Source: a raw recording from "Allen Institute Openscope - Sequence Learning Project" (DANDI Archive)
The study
Head-fixed mice on a wheel passively watch three 2 s natural movie clips (A, B, C) while four visual cortical areas are imaged at two depths each. Random-order sessions precede and follow training with repeated A-B-C. The collection was made to ask whether cortical neurons come to predict a learned sequence, and whether this is common to several areas.

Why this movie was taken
It is one recording of many, not chosen for its content. Awake mouse 686385 (female, 158 days, Cux2-CreERT2;Camk2a-tTA;Ai93 GCaMP6f), V1, 275 µm deep, two-photon, 69 min into its first recorded training session, in the random-order part after 500 A-B-C repeats. GCaMP6f in upper-layer excitatory neurons brightens with firing. Left: fluorescence. Right: dF/F against each pixel's median in this clip, 0 to +36%, so constant activity is hidden. 142 frames, about 0.42 s apart (4 raw frames averaged), 59.26 s; 1.15 µm pixels. Motion-corrected by the authors; bleaching uncorrected; flickering speckle is noise. The authors' cell segmentation failed here. Clips run back to back; grey screens start at 0.8, 4.8, 8.8, 20.8 and 34.8 s. Mean running speed is 0 cm/s throughout.

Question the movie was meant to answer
Which parts of the field, if any, change in fluorescence, when, and is there any relation to the clips or grey screen?

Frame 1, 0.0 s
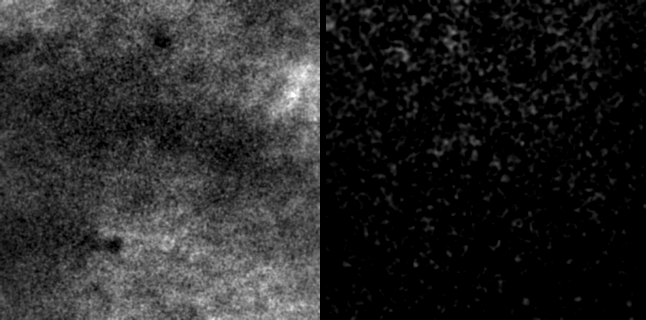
The tissue is upper-layer V1 at 275 µm, where Cux2-lineage excitatory neurons, their dendrites and axons carry GCaMP6f. When these cells fire, calcium enters through voltage-gated channels and the indicator brightens, then decays over several hundred milliseconds. The dense weave of processes, the neuropil, sums the activity of many neurons, local and distant. V1 neurons normally respond to particular features in particular parts of the visual field, so each clip should recruit a different sparse set, and the grey screens remove most visual contrast. The experiment asks whether activity follows the clips, and whether 500 A-B-C repeats have left any trace now that order is random.

At this moment a clip is playing to a motionless mouse, and no neuron stands out as strongly active. Fluorescence comes mostly as a diffuse haze, with very few resolvable cell bodies; a faint ring near the lower dark gap could be a soma with an indicator-poor nucleus. The dark gaps are probably blood vessels, which contain no indicator and absorb light. The dF/F is weak and speckled, slightly higher across the upper half. That could be mild neuropil activity, but a slow baseline drift, bleaching or small change in focal depth would look similar.

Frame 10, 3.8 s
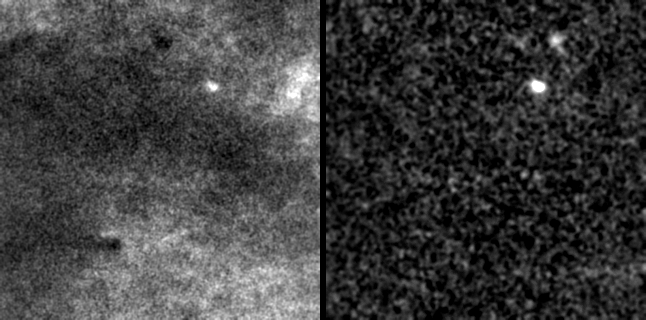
Individual neurons now begin to fire, sparsely and at different times, and the neuropil starts to rise during the first clip after grey. From 2.1 s, still in grey, several compact, soma-sized sites brighten, mostly in the upper right; one near the bright patch was already faintly up at 1.7 s and is strongest at 2.1 s. A cell at the upper left edge joins at 2.5 s and peaks at 2.9 s, just after clip B replaces grey at 2.8 s. Most of the upper right group has dimmed or gone by 3.4 s, a loss compatible with GCaMP6f decay after brief firing. Another site is faint at 3.4 s and by far the brightest at 3.8 s, probably a short burst in one cell, as the indicator accumulates calcium from closely spaced spikes. Above it, a site seen at 2.5 s brightens again.

The early group therefore fired late in grey, and the bright cell about 1 s into clip B. That cell could be responding to the clip, but one occurrence cannot separate this from spontaneous firing. Lack of running excludes locomotion as the trigger. The diffuse signal is about 5% up across the whole field at 3.8 s, too sudden for bleaching or slow drift, so neuropil activity is a plausible source.

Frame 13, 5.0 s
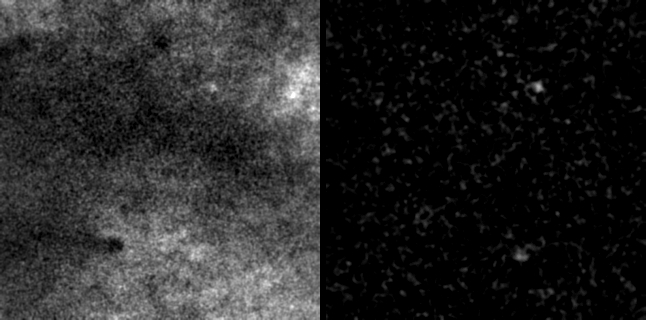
The neuropil signal peaks late in clip B and is lost as grey replaces it, suggesting that many processes lost a shared visual drive together. The diffuse signal is about 6% up at 4.2 s, 1.4 s into the clip, has mostly gone in the 4.6 s frame, which spans the 4.8 s change to grey, and is slightly below baseline at 5.0 s. That is too abrupt for bleaching or slow drift, but not for GCaMP6f, whose decay time is about 0.2 s [PMC6593119]. The signal was slow to build, so either a scene about 1 s into the clip drove it or activity accumulated. One rise and fall cannot show that the clip caused it.

The bright neuron fades over about 1.2 s, long for GCaMP6f after a single spike, so it probably fired a burst or added later spikes. The site above it fades sooner. A cell at the upper left edge flares at 4.2 s, has halved by 4.6 s and is gone by 5.0 s. Another probable soma, below and to the right of the lower vessel, appears weakly at 5.0 s for a single frame; an offset response or spontaneous firing are both possible.

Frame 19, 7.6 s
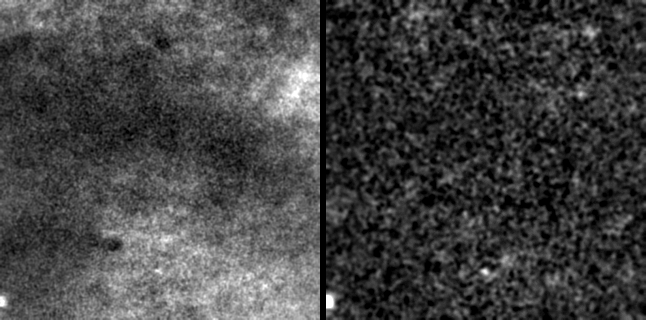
A few neurons fire together in mid-grey, while the neuropil stays quiet. Two neighbouring probable somata near the upper right corner begin faintly at 5.5 s, are strong from 5.9 to 6.7 s, and are nearly gone by 7.1 s; one fades from 5.9 s while the other peaks at 6.7 s, so their bursts overlap without matching. A cell at the upper left edge peaks at 6.3 s, with weaker partners nearby. They start about 0.7 to 1 s after grey onset, too late for a simple offset response, so the firing is probably spontaneous or recurrent; anticipation of the next clip cannot be tested on one event.

The neuropil signal rises by about 6% across the whole field at 7.6 s, 0.8 s into clip B, but is still near baseline at 7.1 s. Clip B also raised it at 3.8 s, so the same delayed rise has now followed both showings. V1 normally responds within about 0.1 s, so the delay points to a scene about 1 s into this clip rather than to clip onset. In other V1 recordings the neuropil responds to visual stimuli more reliably than single cells [PMC5519560]. A cell at the lower left edge and a tiny site below the lower vessel's level brighten too.

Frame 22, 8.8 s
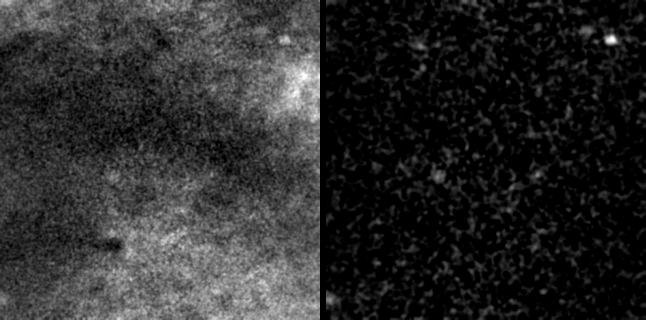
A few neurons fire late in clip B, before the field-wide signal falls at grey onset. One probable soma near the upper right corner is faint at 7.6 s, peaks at 8.0 s, is still strong at 8.4 s and nearly gone at 8.8 s, a course that fits a short burst followed by calcium clearance. A neighbour to its right appears only at 8.8 s, so the two are not driven in lockstep. A cell right of centre and the neuron that burst at 3.8 s both brighten weakly at 8.0 s. The cell at the lower left edge fades steadily, while an elongated structure right of the lower vessel, probably a dendrite or axon, is active at 8.0 and 8.4 s.

The diffuse signal peaks at nearly 9% at 8.0 s, eases at 8.4 s and is back at baseline at 8.8 s. This second fall at the end of clip B strengthens the link to the stimulus. The lumen of the lower vessel, which holds no indicator, barely changes while the surrounding tissue brightens, which argues against stray monitor light and for neuropil. A loss within one 0.4 s frame is about two GCaMP6f decay times, so it needs no other cause. A weak soma-sized site left of centre also appears at 8.8 s, too close to onset to call an offset response.

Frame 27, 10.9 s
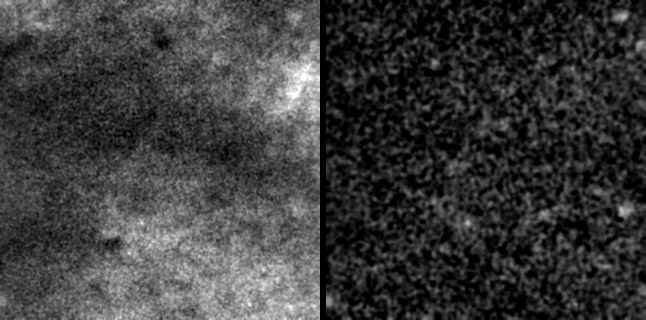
A few neurons fire in mid-grey again, as at 5.5 s, while the neuropil is at its lowest so far. A probable soma right of centre, weakly active at 8.0 s and faded by 9.2 s, is strong at 9.7 and 10.1 s, weaker at 10.5 s and gone by 10.9 s, which fits a second brief burst and calcium clearance. Another at the upper right corner, one of the pair active in the previous grey, lasts from 9.7 s through 10.9 s, so it probably kept firing. Both start almost 1 s after grey onset; a repeat of that lag hints at mid-grey activity, but spontaneous firing remains as likely. The lower left edge cell also fires again, weakly, at 10.1 and 10.5 s.

The field-wide signal bottoms at about 4% below baseline at 9.2 s, recovers through grey and is clearly raised at 10.9 s, just as clip A begins at 10.8 s. Recovery beginning within grey means that ongoing neuropil activity, not only the clips, sets its level. A new soma-sized site at the right edge appears only at 10.9 s, too soon to assign to the clip. Sites missing at 9.2 s may be partly hidden because values below the median are cut off.

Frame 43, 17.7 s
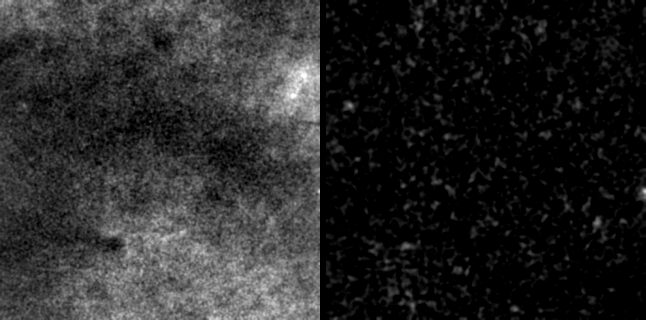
Small, changing groups of neurons now fire while clips A, C, C and A run without a grey screen, as expected if successive scenes recruit different cells. A very bright site at the lower left edge joins two central ones at 12.2 s. All are dim or gone by 13.0 s, which suggests brief bursts. At 14.7 s, as one showing of clip C gives way to the next, many sites across the field are active at once. At 15.6 s another group fires near the bright upper right patch, beside the lower vessel and on both sides of the centre; by 16.4 s other cells, at the top and right, have mostly replaced it. One lower right cell, strong at 14.3 s, stays weakly active through 16.4 s beside a neighbour that bursts at 16.0 s. The two showings of clip C do not recruit obviously the same set, so one repeat cannot separate selectivity from spontaneous firing.

The diffuse signal stays raised by 2 to 3% through most of these clips, reaches 6% at 14.3 and 14.7 s late in clip C, and slips just below baseline at 17.7 s in clip A. It is therefore neither high only in clip B nor low only in grey; scene content and ongoing neuropil activity probably both contribute.

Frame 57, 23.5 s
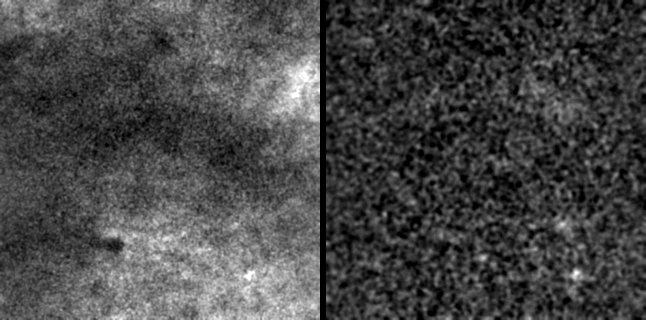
Small, changing groups of cells keep firing, and the diffuse signal falls during grey for the third time. A probable soma at the upper left, faint at 17.7 s, is brighter at 18.1 s together with two others, and all three fade through 18.5 s. At 18.9 s, just after clip C begins at 18.8 s, a cell right of the lower vessel bursts strongly with a weaker one below it; it decays over more than 1 s, long enough to suggest further spikes, and looks elongated by 19.8 s, probably a soma with a process. Lower right cells join at 19.8 s and a cell below the vessel at 20.2 s. All have faded by 20.6 s or soon after.

The diffuse signal is low at 18.5 s, raised by 20.6 s, still up at 21.0 s and below baseline at 21.4 s, 0.6 s into grey. Meanwhile one cell in the upper right corner fires strongly at 21.0 and 21.4 s, beginning within about half a second of grey onset, so grey does not silence every neuron. The signal partly returns by 22.7 s, at the end of grey, then climbs to 7.5% at 23.5 s, 0.7 s into clip B, as different lower right cells fire. This is the third showing of clip B and the third such rise.

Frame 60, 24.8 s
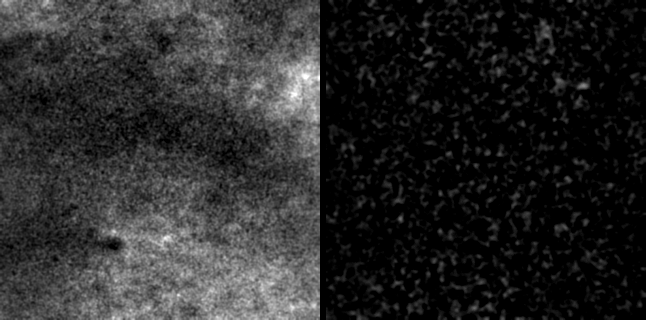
Neurons take turns firing through clip B, and the neuropil then falls silent as clip C replaces it. The lower right cell active at 23.5 s is gone by 24.0 s, while the one above it peaks then and has more than halved by 24.4 s. A site at the bottom edge flares at 24.0 and 24.4 s and is gone by 24.8 s. Two neighbouring probable somata beside the upper right patch appear strongly at 24.4 s and are only faint by 24.8 s, suggesting brief, nearly synchronous firing, perhaps from shared input. Earlier showings of clip B brought no comparable burst from this pair, so the succession is not a fixed response.

The diffuse signal peaks at about 8% at 24.0 s, 1.2 s into the clip, eases at 24.4 s and is back at baseline at 24.8 s, with no grey due. Its time course matches that of 7.6 to 8.8 s, also in clip B, although here another clip follows rather than grey. The fall therefore belongs to the end of clip B's drive, not to the grey screen. The loss within one frame is compatible with GCaMP6f clearance, and the lower background makes the fading pair look dimmer.

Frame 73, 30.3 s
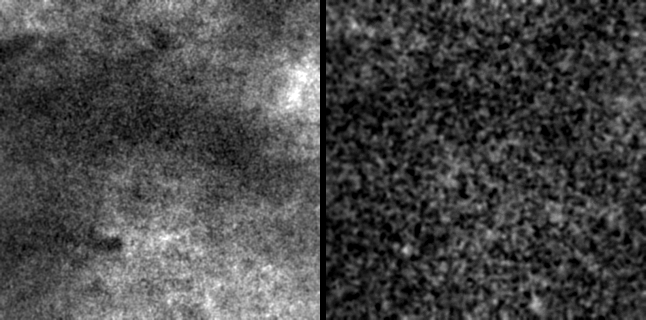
Neurons keep firing sparsely while the field-wide signal stays low through two showings of clip C, then peaks late in clip B. A bottom-edge cell, quiet at 24.8 s, fires again at 25.2 s and fades through 25.6 s. At 25.6 s, one of the pair beside the upper right patch is brighter than at 24.8 s, so it probably fired again, now without its partner. Weaker soma-sized sites appear left of centre and lower in the field. All are lost by 26.5 s, compatible with brief firing and calcium clearance. A central cell then fires at 26.9 and 27.3 s, early in the second clip C.

The diffuse signal is lowest at 27.7 s, 0.9 s into clip C, returns slightly above baseline by 28.6 s and holds there through the first second of clip B, which starts at 28.8 s. It then reaches 7.6% at 30.3 s, 1.5 s into the clip. All four showings of clip B so far have raised it at a similar phase, while clip C at 24.8 and 26.8 s did not. A scene in clip B acting on the neuropil explains this best. Two compact sites stand out at 30.3 s, left of the lower vessel and near the bottom edge, probably active cells.

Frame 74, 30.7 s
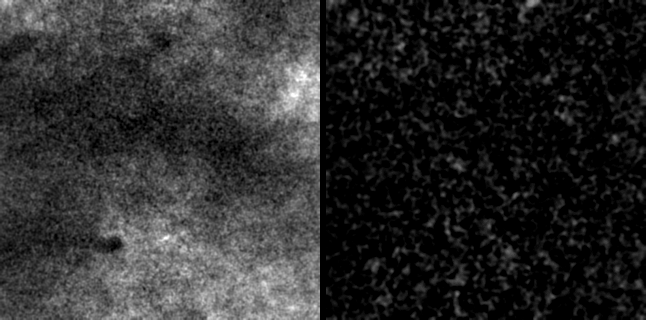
The neuropil signal drops back within one frame as clip C replaces clip B at 30.8 s, with no grey due, much as at 24.8 s. The field goes from about 8% up to near baseline. GCaMP6f decays in about 0.2 s [PMC6593119], so processes that stop firing together can lose most of their signal in 0.4 s. The fall reaches every part of the field and differs little between them, as expected if a widespread set of axons and dendrites lost a common drive. The tissue pattern does not shift or blur with the change, so movement is not needed to explain it.

The two compact sites seen at 30.3 s, left of the vessel and near the bottom edge, are no longer clear. Brief firing followed by calcium clearance would fit. One site at the top edge brightens against the fall, so it is probably a newly active cell, while a weak patch near the centre persists. Firing right at the clip boundary cannot be assigned to either clip.

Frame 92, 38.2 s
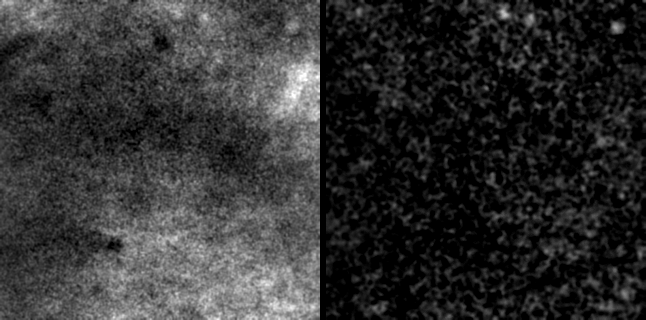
Single neurons keep firing, even in grey, while the diffuse signal sinks through two showings of clip C and the grey screen. An upper left cell fires at 31.5 s, a lower one at 31.9 s, another left of and below the lower vessel at 33.2 s, and a top-edge cell strongly at 33.6 s. At 34.5 s, late in the clip, only weak sites show. The upper left cell then gives the strongest event: it begins at 34.9 s, as grey arrives at 34.8 s, peaks at 35.3 s beside a second bright cell next to the upper right patch, and decays to a faint remnant by 36.1 to 36.6 s. Both start within about 0.5 s of grey onset, so an offset response is possible, though the upper left cell's firing in clip C shows that it does not need grey.

A top cell is active from 37.4 to 38.2 s, strongest at 37.8 s, and one near the upper right corner at 38.2 s.

The diffuse signal falls furthest within grey, to nearly 8% below baseline at 36.1 to 37.0 s, then jumps above it by 37.4 s, 0.6 s into clip B, and holds through 38.2 s. This fifth rise in clip B again spans the whole field, as shared neuropil drive would.

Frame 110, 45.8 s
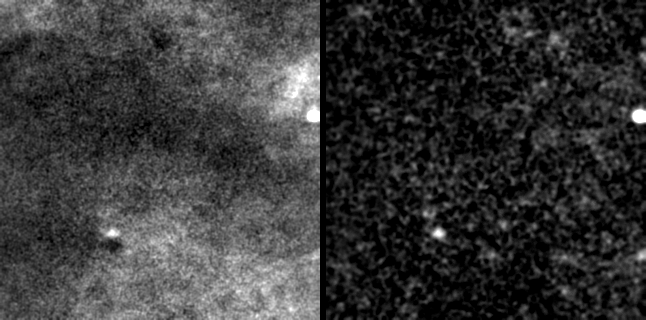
Neurons fire in small changing groups through four grey-free clips, and two then fire strongly in clip B. A lower right cell is bright at 40.8 s and gone by 42.0 s, and a cell in the upper field left of centre fires at 41.2 s, early in clip A. An elongated structure near the centre, probably a dendrite or a soma with a process, brightens at 42.5 and 42.9 s while everything else is dark. At 43.3 s, 0.5 s into clip C, a cell right of centre and weaker sites near the bottom are active; all are lost by 44.6 s, as expected after brief firing. At the right edge a soma-sized site appears at 45.4 s and at 45.8 s, 1 s into clip B, exceeds the display range, probably a high-frequency burst. Another, against the lower vessel, rises to 44.1 s, is absent at 44.6 s and is brighter still at 45.8 s, so it probably fired twice, in C and in B.

The diffuse signal shows only a small bump at 39.9 s, 1.1 s into clip B, sinks through clip A to its lowest, 9% below baseline, at 42.5 s, and stays low through clip C. It then rises field-wide through clip B to nearly 4% at 45.8 s. Grey is not needed for low signal, and clip B raises it by very different amounts from a drifting baseline, so brain state probably sets the gain.

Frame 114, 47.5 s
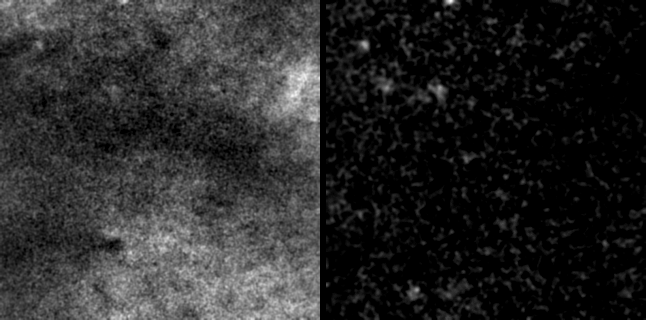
A relay of briefly active neurons crosses the change from clip B to clip A at 46.9 s, and the diffuse signal then falls with no grey screen. The strong right-edge cell fades from 46.2 s and is lost by 47.1 s, consistent with calcium clearance after a burst. The site against the lower vessel dims as its upper neighbour peaks at 46.2 s, so the two fire in turn. Late in the clip, at 46.7 s, a top-edge cell bursts most strongly and others right of centre, in the upper right and at lower right are active with it, possibly through shared input. The upper right one is the neuron that burst at 3.8 s and brightened at 8.0 s, also in clip B, so it may prefer this clip, but at a varying moment. The top-edge cell is still fading at 47.5 s, so it probably kept firing. A central site at 47.1 s and weaker upper left sites at 47.5 s could be responses to clip A.

The diffuse signal peaks at about 7% at 46.2 s, 1.4 s into clip B, and declines before the boundary, reaching baseline by 47.5 s. Peak and fall keep the phase seen in earlier showings of clip B, which favours neuropil driven by one of its scenes.

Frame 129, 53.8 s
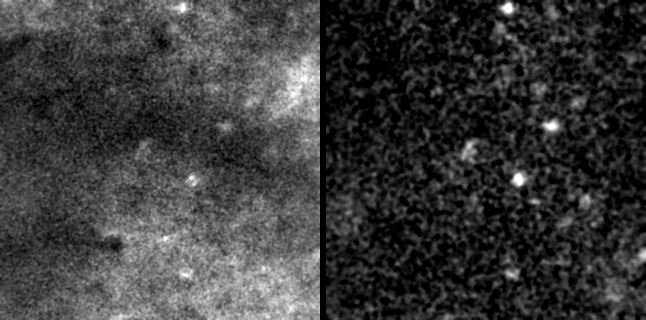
Several neurons now fire together strongly, about 1 s into the clip B that starts at 52.9 s, after three clips in which only a few were active at a time. One upper left cell stands out at 48.8 and 49.2 s. It gives way to weaker sites at 49.6 s, to the upper right cell that also fired at 8.0 s, now at 50.0 s and again in clip B, and to a close pair right of the lower vessel at 50.4 s. A neighbouring upper left cell bursts at 50.9 s, at the change to clip C, and two cells near the top follow at 51.7 s. A central cell, ring-shaped as a soma with an indicator-poor nucleus would be, is active from 52.5 s through 53.8 s, so it began before clip B and kept firing. The cell below and to its right joins at 53.4 s; cells to its right and at the top edge are bright only at 53.8 s, which fits near-synchronous bursts from shared input. The two to its right were also active late in clip B at 46.7 s.

The diffuse signal makes a small peak at 50.0 s, 1.1 s into one clip B, falls through clip C and climbs from 53.4 s in the next. All nine showings of clip B have now raised it after about half a second, although by unequal amounts.

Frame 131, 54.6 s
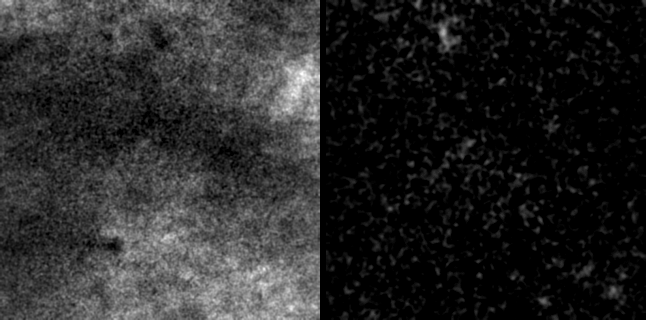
The strongly active group shuts off as other neurons briefly take over, and then the neuropil falls silent near the end of clip B. By 54.2 s the bright cell below and right of the centre, those to its right and the one at the top edge have lost about half their signal, and by 54.6 s they are almost gone, as expected if their bursts ended and GCaMP6f calcium cleared. The longer-lasting central cell and a lower cell fade more slowly, while a compact site above the centre and cells at lower right brighten at 54.2 s. One structure left of the upper dark gap, faint at 54.2 s, is brighter at 54.6 s against the fall, so it is probably a newly active cell with nearby processes.

The diffuse signal peaks at about 5% at 54.2 s, 1.3 s into the clip, and is just below baseline at 54.6 s, in a frame that includes the change to clip A at 54.9 s. Rise about 1 s into the clip and loss near its end repeat the courses at 7.6–8.8, 23.5–24.8 and 45.8–47.5 s, all in clip B, so a scene in that clip is the likeliest driver.

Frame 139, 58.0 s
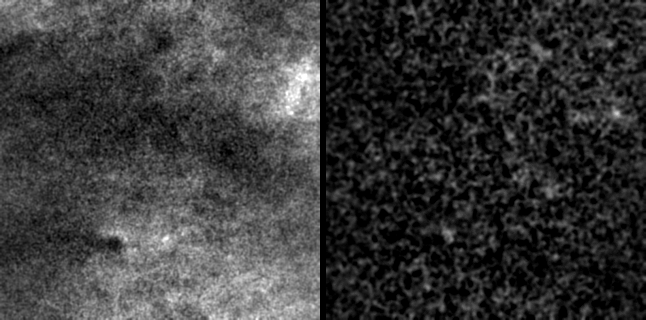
A single neuron fires hard just after clip A replaces clip B at 54.9 s, and then the tissue stays nearly silent for most of two showings of clip A. The soma-sized site, near the bottom edge, is absent at 54.6 s, very bright at 55.1 s and mostly faded by 55.9 s, which fits a short burst cleared within GCaMP6f's decay. A weaker partner to its right shares this course. Their timing allows a response to the new clip, but one event cannot show it. The structure left of the upper dark gap lingers faintly until 56.3 s, so its cell probably fired again.

The diffuse signal is lowest at 56.3 s, late in the first clip A, flickers around baseline in the second and rises field-wide to about 4% at 58.0 s, 1.1 s into that clip, for a single frame so far. Clip B is therefore not required for a rise, although the first clip A brought none, so ongoing neuropil activity probably adds to any clip response. A cell right of centre, active from 57.6 s, persists weakly, joined by faint sites in the upper right and against the lower vessel.

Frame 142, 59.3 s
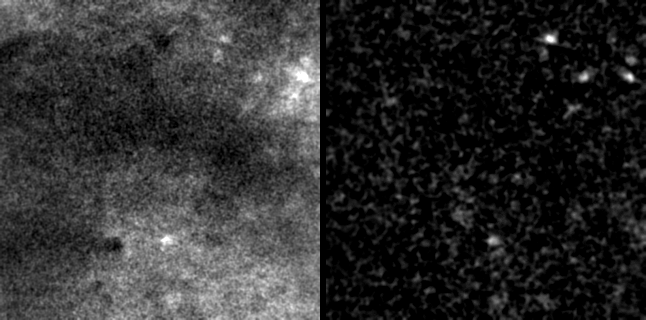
Neurons fire one after another across the change between two showings of clip A at 58.9 s, while the neuropil signal flickers. A soma-sized site at the upper right patch's upper edge is very bright at 58.4 s, late in the clip, then decays through 58.8 s to a faint remnant at 59.3 s, which fits a burst and GCaMP6f clearance. A cell right of the lower vessel peaks at 58.8 s, with weaker lower right and upper right sites. By 59.3 s it has dimmed, and a top cell and two beside the patch are newly bright. These could be early responses to the new clip, but spontaneous firing fits too.

The diffuse signal is at baseline at 58.4 s, about 3% up at 58.8 s and lower again at 59.3 s. These single-frame swings in clip A lack the build-up over about a second that clip B brought. Overall, sparse firing continues in clips and grey alike, while the neuropil rose in every showing of clip B, peaking 1.1 to 1.5 s after its onset. That is a clip-locked population response; it is not evidence of a learned prediction, because it follows the clip itself whichever stimulus came before.

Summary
Upper-layer excitatory V1 neurons carry GCaMP6f, which brightens as spikes let calcium enter and dims as calcium is cleared. The neuropil pools signals from many dendrites and axons. Over 59 s, neurons fired sparsely in small, changing groups, about equally during clips and grey. The sites are about 9–16 µm across, as somata are, and most were gone within about 0.4–1.5 s, which fits brief bursts; in this mouse line even close-up imaging misses many single spikes [PMC8060029]. Strong events in grey came at 2.1–2.5, 5.9–6.7, 9.7–10.5, 21.0–21.4 and 35.3 s. Strong events during clips included a lower left cell at 12.2 s, one right of the lower vessel at 18.9 s, a right-edge cell at 45.8 s, a top-edge cell at 46.7 s, a group at 53.8 s and a bottom-edge cell at 55.1 s.

A diffuse signal also rose and fell across the whole field, highest at 8.0, 24.0, 30.3 and 46.2 s, all in clip B, and lowest at 36.1–37.0 s in grey and at 42.5 s in clip A. The indicator-free vessel lumens changed about five times less than the tissue around them, and the tissue pattern did not shift, so neuropil is the likeliest source rather than monitor light or sideways movement. The mouse did not run, so locomotion did not drive these changes.

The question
Two things change: scattered soma-sized sites, and a field-wide neuropil signal. The neuropil signal follows the clips. In all nine showings of clip B it rose, by about 2–10%, and peaked 1.1–1.5 s after onset, whether grey, A, B or C came before; it then fell near the clip's end, whatever came next. Clips A and C gave no such consistent rise, although single rises occurred in A at 10.9 and 58.0 s and in C at 14.3–14.7 s. In four of the five grey screens the signal sank, partly because clip B's drive had ended. Low signal is not specific to grey.

Single cells show only a weak relation. As many sites were active per grey screen (about 7) as per clip (about 6–8), and their firing began at no preferred time in grey. The pattern of active sites was slightly more alike between showings of the same stimulus than of different ones, beyond chance, but few cells repeated reliably. No sequence prediction is shown.

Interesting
1. The neuropil rises about 1 s into clip B and not at its onset, so a scene within the clip probably drives many inputs at once. In other V1 work neuropil responses are more reliable than those of single cells [PMC5519560]. A recording of this mouse from the day before, with no A-B-C training session on record by then, shows a similar rise, so training is unlikely to have created it. Confidence is high for the locking, moderate for the neuropil as its source. Compare frames of clip B with the response, and reorder its scenes.

2. Groups fired almost together, such as the pair beside the upper right patch at 24.4 s and several cells at 53.8 s. They may share input or belong to an ensemble; at 25.6 s only one of the pair was active, so any coupling is loose. Two of the 53.8 s cells also fired at 46.7 s, again in clip B. Confidence is moderate for synchrony, low for its cause. Test whether the same cells co-fire on many clip repeats and in darkness.

3. The size of clip B's response varied about fivefold, from under 2% at 39.9 s to about 10% at 46.2 s, and the baseline sank deeply around 36 and 42 s in a mouse that never ran. Changing arousal, adaptation after an immediate repeat of clip B, or slow axial movement could contribute. Confidence is high for the variation, low for its cause. Record pupil size, and track depth with a calcium-insensitive marker.

